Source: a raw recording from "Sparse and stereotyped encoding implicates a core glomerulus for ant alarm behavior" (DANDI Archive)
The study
The authors image odour-evoked calcium responses in the antennal lobe, the brain's first smell centre, of living clonal raider ants (Ooceraea biroi), asking how alarm pheromones are represented across glomeruli and how alike this is between individuals.

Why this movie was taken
It is one of many recordings, across ants, of alarm pheromones, general odorants or paraffin oil (control); this ant belongs to the unilateral alarm pheromone set. A worker 98-104 days into adulthood (ie1-DsRed, ObirOrco-QF2, 15xQUAS-GCaMP6s) received 12% 4-methyl-3-heptanone from 2.3 to 7.3 s. GCaMP6s in olfactory sensory neuron axons brightens as calcium rises. Right antennal lobe; up is lateral, right anterior, though the picture may be rotated or mirrored. Two-photon, 0.83 volumes/s, 40 frames, 0 to 47.18 s; 0.385 µm per pixel. Left: fluorescence, dim planes brightened, fixed contrast. Right: largest dF/F among planes against the first two volumes, black (0% or less) to white (+448%); falls are not shown. Both project 8 of 33 planes (35-140 µm deep, 15 µm apart), so depth is lost and tissue between planes is missing. Sideways movement was cancelled per plane; depth drift or movement can still cause speckle, patches or bright edges. Bleaching is uncorrected.

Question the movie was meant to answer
Does fluorescence in the antennal lobe change around the odour pulse, and if so where, when and for how long?

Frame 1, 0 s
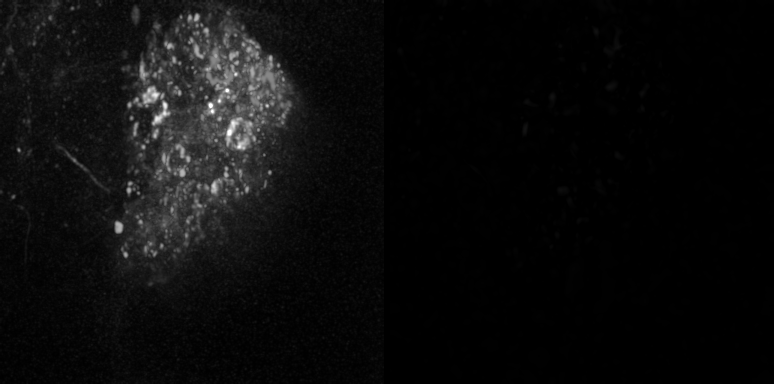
The olfactory sensory neurons are at rest here, about 2 s before the pheromone arrives. Their cell bodies lie in the antenna, and their axons enter the antennal lobe and end in glomeruli, synaptic knots where they contact projection neurons and local interneurons. In insects, neurons sharing a receptor generally converge on the same glomerulus, so an odour becomes a spatial pattern of activity; clonal raider ants have roughly 500 glomeruli. When an odorant opens the receptor-Orco channel, the neuron fires, and calcium enters its terminals through voltage-gated channels, brightening GCaMP6s. The experiment asks which terminals 4-methyl-3-heptanone, an alarm pheromone, recruits and how long their calcium stays high. Earlier work in this species found that alarm pheromones activate only a few glomeruli.

Resting GCaMP6s already outlines the lobe as a dense, granular mass of axons, with several ring-like profiles that are probably glomeruli whose terminals are concentrated at the rim. The brightest puncta may be axon swellings or clumped indicator, so brightness alone does not mean activity. The dF/F map is almost black, with only faint scattered flecks, as expected because this volume helps define the baseline. No glomerulus-sized calcium rise is present yet.

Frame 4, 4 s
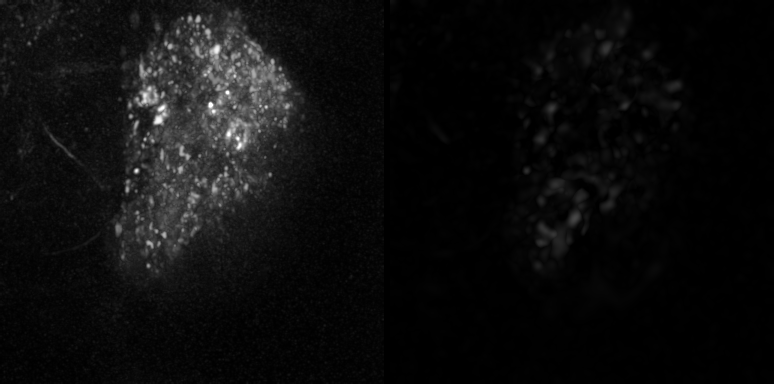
The ant's brain appears to be shifting in depth just as the pheromone arrives, so this interval does not yet show a clear olfactory response. Weak dF/F patches spread over much of the lobe by about 2 s and strengthen by 4 s, most densely toward the narrow, nominally medial end. Part of the step at 2 s is only the move away from the two volumes that define the baseline. A few patches could be terminals beginning to load calcium, since odour delivery began at 2.3 s, but in a steadier recording of this ant with the same odour no glomerulus had clearly risen by 4 s.

Anatomy argues that movement makes up much of the rest. One ring-like glomerular profile breaks up, another loses its outline, a bright body at the lobe margin dims to about 60% of its starting fluorescence, and a thin process outside the lobe shifts and leaves its own dF/F trace. Some of these changes had started by 1 s, before odour. Muscle contraction or haemolymph pumping could have displaced the tissue. A real response should fill whole glomeruli, and persist while the anatomy stays still.

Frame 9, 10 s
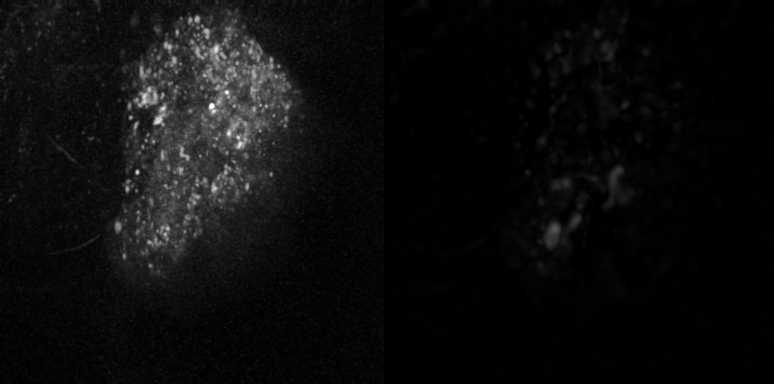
Two groups of olfactory terminals probably begin to respond to the pheromone here. The scattered patches of 4 s weaken, but from about 6 s, with the odour still on, a curved patch on the nominally anterior side and a compact spot near the narrow, nominally medial end climb together and keep climbing after odour offset at 7.3 s. By 10 s they reach about 70% and 100% dF/F. At the medial spot, puncta around a dark centre brighten into a ring from 7-8 s, as expected if terminals at a glomerular rim load calcium.

The late rise does not count against a response. In a steadier recording of this ant with the same odour, two sites matching these to within about 3 µm also began rising at about 6 s and peaked near 11 s; with another alarm pheromone, 6-methyl-5-hepten-2-one, neither did. Odour travel and accumulating calcium probably cause the delay. Movement still contributes: the medial spot already carried a patchy signal at 4 s, and one thin process outside the lobe fades. Bright glomerular profiles elsewhere hardly brighten, so any activation is sparse.

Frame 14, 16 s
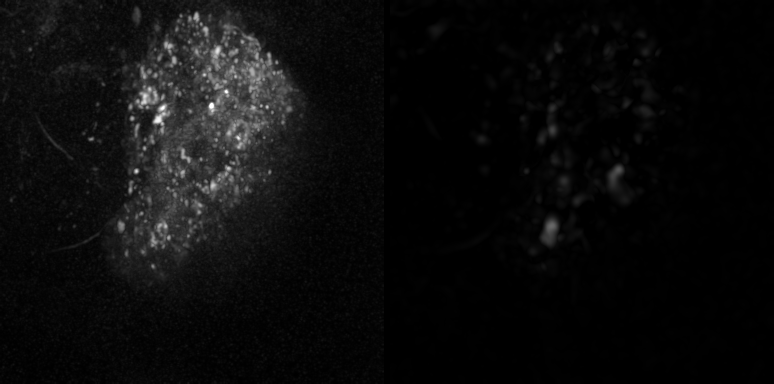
The two glomerular sites reach their peak and begin to decline, behaving much as slow pheromone responses do in this ant. The medial spot peaks at about 170% dF/F near 12 s and the anterior patch at about 110% near 13 s; by 16 s, almost 9 s after odour offset, they have fallen to roughly three quarters and nine tenths of those values. Smaller patches beside them fade. In the steadier recording of this ant with the same odour, the matching sites also stayed high from about 10 to 16 s, and a study of younger ants measured the response peak over volumes 9-14, about 10-16 s (PMC11265976). Lingering pheromone or slow calcium clearance could hold the signal up; the movie cannot tell which.

The tissue is still moving in depth, so the sizes of these rises are uncertain. A ring profile in the mid-lobe weakens and one thin process outside the lobe shortens while the medial ring stays clear, and some of the ring's brightening could come from its settling into view. A third, mid-lobe glomerulus that responded in the other recording stays dark here, perhaps because it lies between the displayed planes.

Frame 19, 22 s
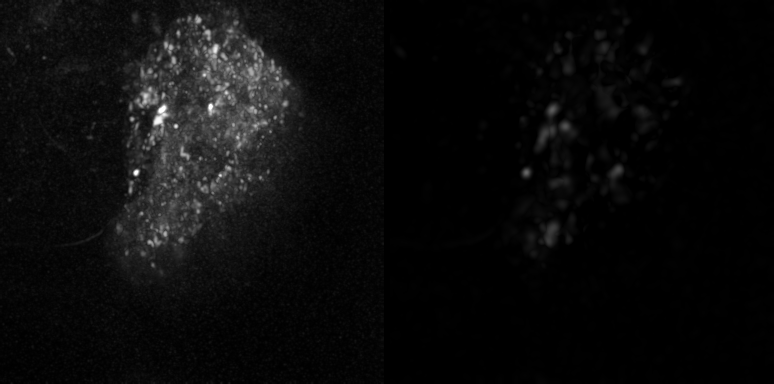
The two responding sites are probably clearing calcium while tissue movement jerks their signal up and down. The medial spot drops from about 130% to 75% dF/F between 16 and 17 s and then stays between about 65% and 90%, and its ring dims into scattered puncta. The anterior patch dims and recovers on almost alternate volumes, weak at 17, 19 and 22 s but strong at 18 and 21 s. GCaMP6s decays too slowly to explain such swings easily, so rhythmic displacement, perhaps pumping sampled slowly, is more likely on top of a slow fall. In the steadier recording of this ant the matching sites decline over the same seconds.

New dF/F patches strengthen along the nominally posterior side from 19 s, about 12 s after odour offset. There a punctum at the lobe margin and the neighbouring pair of bright bodies intensify, while a thin process outside the lobe fades. This late, patchy gain probably reflects continuing depth drift; delayed firing cannot be excluded, but no whole glomerulus clearly fills there.

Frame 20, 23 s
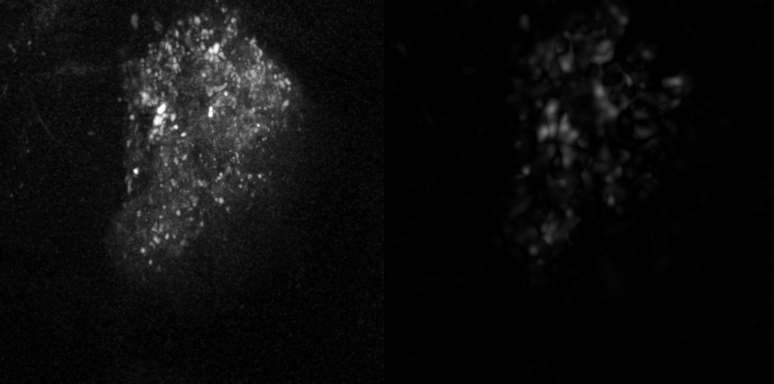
The brain appears to make an abrupt depth shift here, the clearest so far, rather than the olfactory terminals firing. Within about one volume, nearly 16 s after odour offset, dF/F patches strengthen across the lateral and middle lobe and the posterior side. At the same time the anatomy changes: the thin process outside the posteromedial lobe disappears, a faint fibre beyond the posterolateral margin lengthens, and many puncta rearrange.

The dF/F pattern also argues against a calcium response. Signal collects in curved strips and wedges around dark, rounded spaces, probably because glomerular borders now lie where other tissue lay during the baseline; active terminals should instead fill their own glomeruli. The anterior patch shrinks to small spots and the posterior marginal punctum dims while neighbouring patches gain, so signal is redistributed as well as increased. A local calcium rise could be hidden beneath this, but none can be separated from the movement.

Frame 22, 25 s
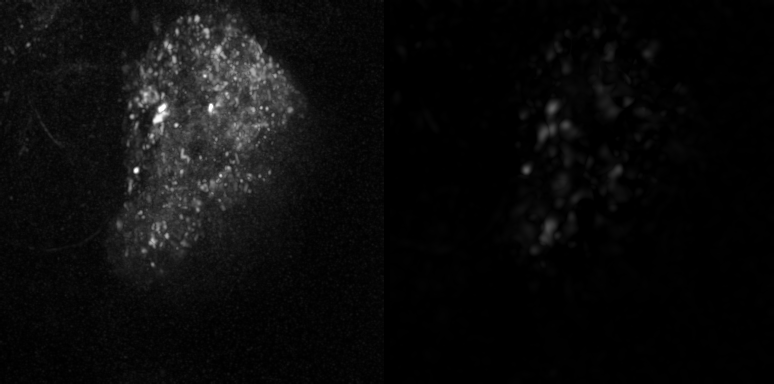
The brain appears to be settling partway back after its depth shift, and most of the widespread dF/F signal goes with it. Patches across the lateral and middle lobe weaken by 24 s and are mostly faint by 25 s. Calcium clearance could be this fast, so speed alone does not decide. However, the thin process outside the posteromedial lobe, lost at 23 s, reappears at 24 s and is fainter at 25 s, while puncta rearrange again. Tissue returning toward its baseline planes explains both changes together.

The return is incomplete, since the curved fibre beyond the posterolateral margin is still visible. Signal also remains around the posterior pair of bright bodies, and the posterior marginal punctum brightens again; a small residual offset probably explains these. At the medial and anterior sites about half of the peak dF/F is left, nearly 18 s after odour offset. That could be the tail of the pheromone response, since about a third to a half was left at the matching sites in another recording of this ant, but displacement adds to it by an unknown amount.

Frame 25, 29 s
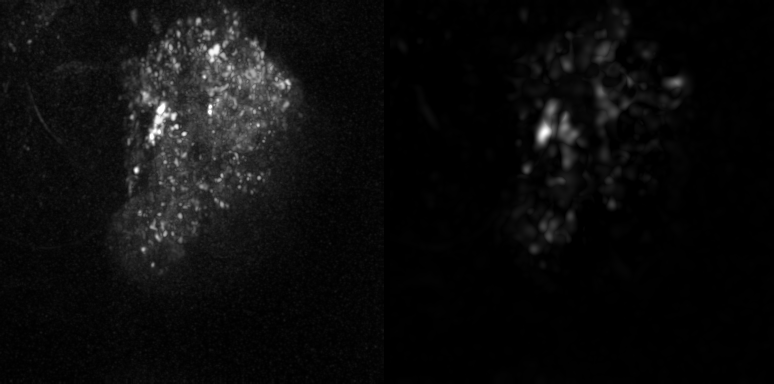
The brain probably drifts away from its baseline depth again, this time over several volumes rather than in one jump, so the strongest dF/F signal so far need not mean that olfactory terminals are firing. Signal beside the posterior pair of bright bodies climbs at 27, 28 and 29 s. Over the same volumes, new puncta appear along the medial side of the pair and extend it into a chain, as expected if bright axon swellings or clumped indicator were entering the imaged planes.

Anatomy elsewhere changes in step: the fibre beyond the posterolateral margin sharpens while the thin posteromedial process fades, as in the 23 s shift. Puncta at the anterior tip brighten with their own dF/F patch, and fine rings of signal outline dark, rounded spaces in the lateral lobe, suggesting displaced glomerular borders. The steep posterior rise could include calcium, but it continues a creep under way since about 19 s, steepens only almost 20 s after odour offset, fills no recognisable glomerulus and has no counterpart in another recording of this ant with the same odour, making a delayed pheromone response unlikely.

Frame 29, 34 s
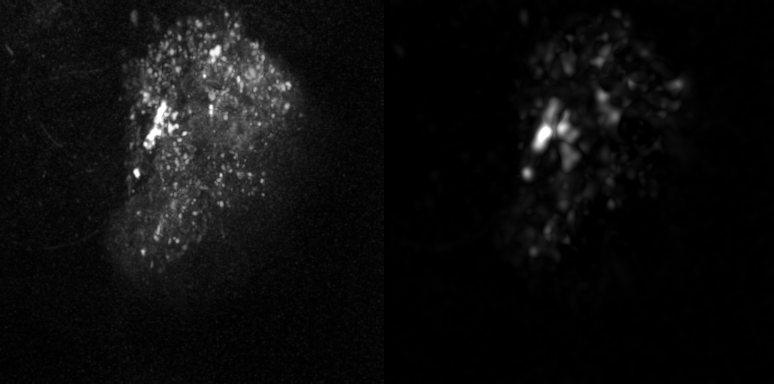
The posterior lobe now follows its own course: signal keeps growing at the posterior bodies while other sites flicker or fade, so the tissue is probably deforming locally rather than responding to pheromone. The elongate body dips at 31 s, jumps at 33 s and is slightly stronger at 34 s, nearly 27 s after odour offset, as its puncta merge into one continuous streak; its brightest part is beyond the display's upper limit. The posterior marginal punctum strengthens from 31 s. Bright axon swellings or clumped indicator moving into the imaged planes fit this better than whole glomeruli filling with calcium.

At 30 s, faint signal spreads through the medial end and mid-lobe, together with a rounded patch and a row of small spots over the medial part of the anterior site, then largely vanishes by 31 s. Such a brief, many-sited flash is probably a displacement rather than renewed firing. By 34 s the posterolateral fibre has faded and a posteromedial process is visible, partly reversing the 29 s anatomy without lowering the posterior signal. One shared depth shift, as I suggested at 29 s, is therefore too simple; uneven movement, or less likely a slow local calcium rise, must contribute.

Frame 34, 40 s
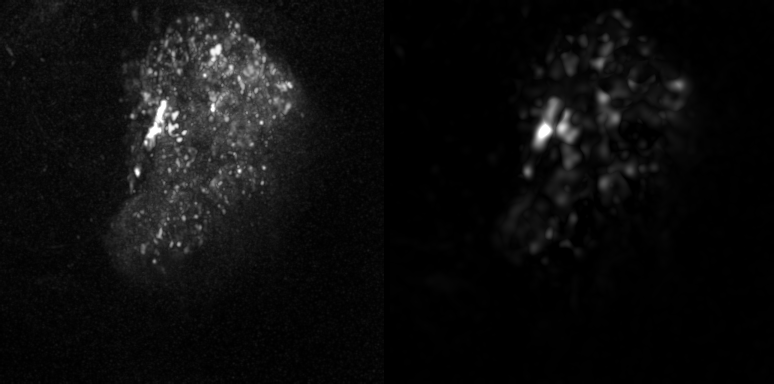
The posterior bodies stop gaining signal and hold a plateau, while another movement between 38 and 39 s probably brings different glomeruli into the imaged planes. The elongate streak and its neighbouring puncta keep nearly the same shape and dF/F to 40 s, almost 33 s after odour offset. A lasting local displacement explains this more easily than terminals holding calcium high with no decay, although sustained firing cannot be strictly excluded.

At 39 s a rounded patch with a darker middle appears on the anteromedial side of the mid-lobe, beside a row of small spots, and both persist at 40 s. It returns to the place that flashed at 30 s and, faintly, at 35 s, overlapping the medial part of the anterior site that responded early on, and it resembles a glomerulus with terminals at its rim. However, over the same volume the medial end changes from scattered puncta to a smoother, rounded outline, and the posterior marginal punctum shrinks. Such abrupt, repeated and simultaneous changes favour movement over delayed recruitment by the pheromone.

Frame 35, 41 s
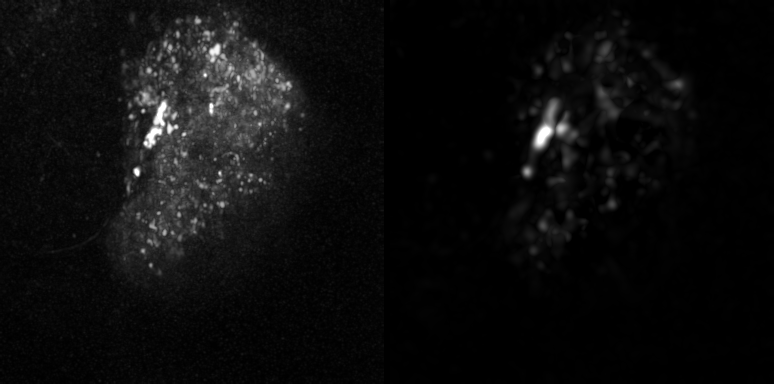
The brain probably shifts back toward its earlier depth here, and the late glomerulus-like patch disappears with the movement. The rounded anteromedial patch that appeared at 39 s is gone by 41 s, as are most neighbouring spots. The lateral and mid-lobe patches also weaken. Calcium could fall appreciably in one volume, but the anatomy changes too: the medial end returns from a smooth, rounded outline to scattered puncta, a small ring profile sharpens in the mid-lobe, and the thin posteromedial process reappears as a long, curved fibre. The patch was therefore probably a glomerular border passing through the imaged planes, not late recruitment by the pheromone.

The posterior bodies do not follow this reversal. The elongate streak stays at least as strong and the marginal punctum becomes rounder and brighter, while the puncta beside the streak dim by about a third. This supports uneven, local tissue deformation, nearly 34 s after odour offset, although a slow local calcium rise remains possible.

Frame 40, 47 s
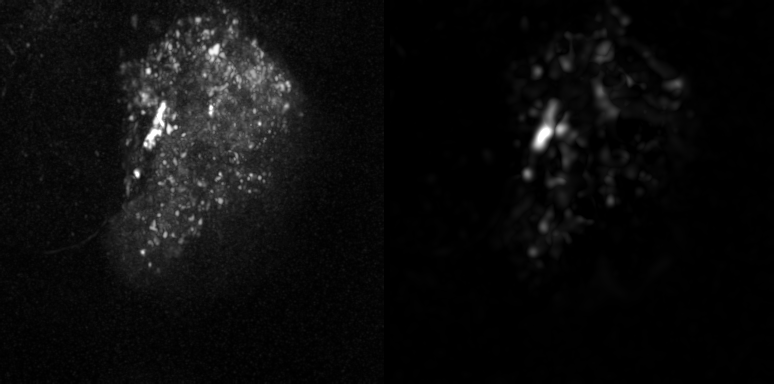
The posterior bodies end the recording on a plateau, long after the probable pheromone response of two other sites has faded. The elongate streak keeps its shape and strong dF/F to 47 s, almost 40 s after odour offset, while the marginal punctum beside it only wavers. Calcium held this steady would need sustained firing, so bright axon swellings or clumped indicator left displaced from their baseline position remain the likelier source.

At 44 s rounded patches and spots return on the anteromedial side of the mid-lobe, where they were seen at 30 and 39 s, and are mostly gone by 45 s. Puncta in the same region rearrange over that volume, so this repeat supports glomerular borders moving briefly through the imaged planes.

Across the movie, the strongest signal came late and followed changes in anatomy. Only the medial and anterior sites rose from about 6 s, peaked at 12-13 s and then declined, as their counterparts did in another recording of this ant with the same odour. They are the probable response; other responses hidden by movement, or between the displayed planes, cannot be excluded.

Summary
Olfactory sensory neurons carry odour signals from the antenna to glomeruli in the antennal lobe. When they fire, calcium enters their terminals and GCaMP6s brightens. At rest (0 s), axon puncta and ring-like glomerular profiles already outline the lobe. Weak dF/F patches spread by 2-4 s, partly from leaving the baseline volumes and partly from movement, since some anatomy had begun changing by 1 s, before odour. From about 6 s a compact medial spot and a curved anterior patch climbed together, peaked at 12-13 s at about 170% and 110% dF/F, and fell to about half by 25 s, with movement adding jumps at 17-22 s.

An abrupt shift at 23 s spread signal across the lobe and largely reversed by 25 s. Bodies on the posterior side gained slowly from about 19 s, steeply from 27 s, and held a plateau from 33-34 s to 47 s. Rounded anteromedial patches came and went at 30, 39-40 and 44 s. Puncta, rings and fibres changed alongside these later events, so uneven tissue movement in depth is their likeliest cause.

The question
Yes, fluorescence probably changes in response to the odour, at two sites, although movement blurs the answer. The medial and anterior sites begin rising during the 2.3-7.3 s pulse, peak about 5-6 s after it ends and then decline (10, 16 and 22 s). In another, steadier recording of the same ant and odour, sites matching to within about 3 µm rise at the same time, peak near 11 s and fall to half by about 20-24 s; with a different alarm pheromone they do not light up. Two responding sites fit the sparse coding known for this odour, to which a median of two regions responded in two-month-old ants (PMC11265976). The sizes of the rises are uncertain, because puncta and rings moved there too, and a third glomerulus active in the other recording stayed dark here.

The strongest signal, at the posterior bodies (29, 34 and 47 s), rose steeply almost 20 s after odour offset, never cleared and was absent from the other recording, so it is probably not a response. The 23 s rise accompanied an obvious anatomical shift. Further small responses, hidden by movement or lying between displayed planes, cannot be excluded.

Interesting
1. The lobe deforms unevenly: the posterior bodies kept their signal at 41 s while other regions reversed, and the anterior patch alternated between volumes at 17-22 s. Muscle contraction or haemolymph pumping could pull on the brain. I am fairly sure of the movement, not its source. Faster single-plane imaging with a calcium-insensitive label, plus video of the body, with odour and oil trials, would test this.

2. Several glomeruli look like rings, clearest at 0 s, and the medial site brightened as a ring around 12 s. Sensory terminals may occupy the rim, leaving the core to other neurons. I am moderately confident, because projection removes depth. Dense optical sections with synaptic and projection-neuron labels would show this.

3. The posterior bodies are exceptionally bright and become an elongate streak. In this three-month-old worker, of a species that can live up to a year (PMC11265976), they could be axon swellings, clumped indicator or, less likely, active terminals. My confidence in any identity is low. Fixed-tissue GCaMP and axon staining, compared across ages and with unlabelled ants for autofluorescence, could distinguish these.

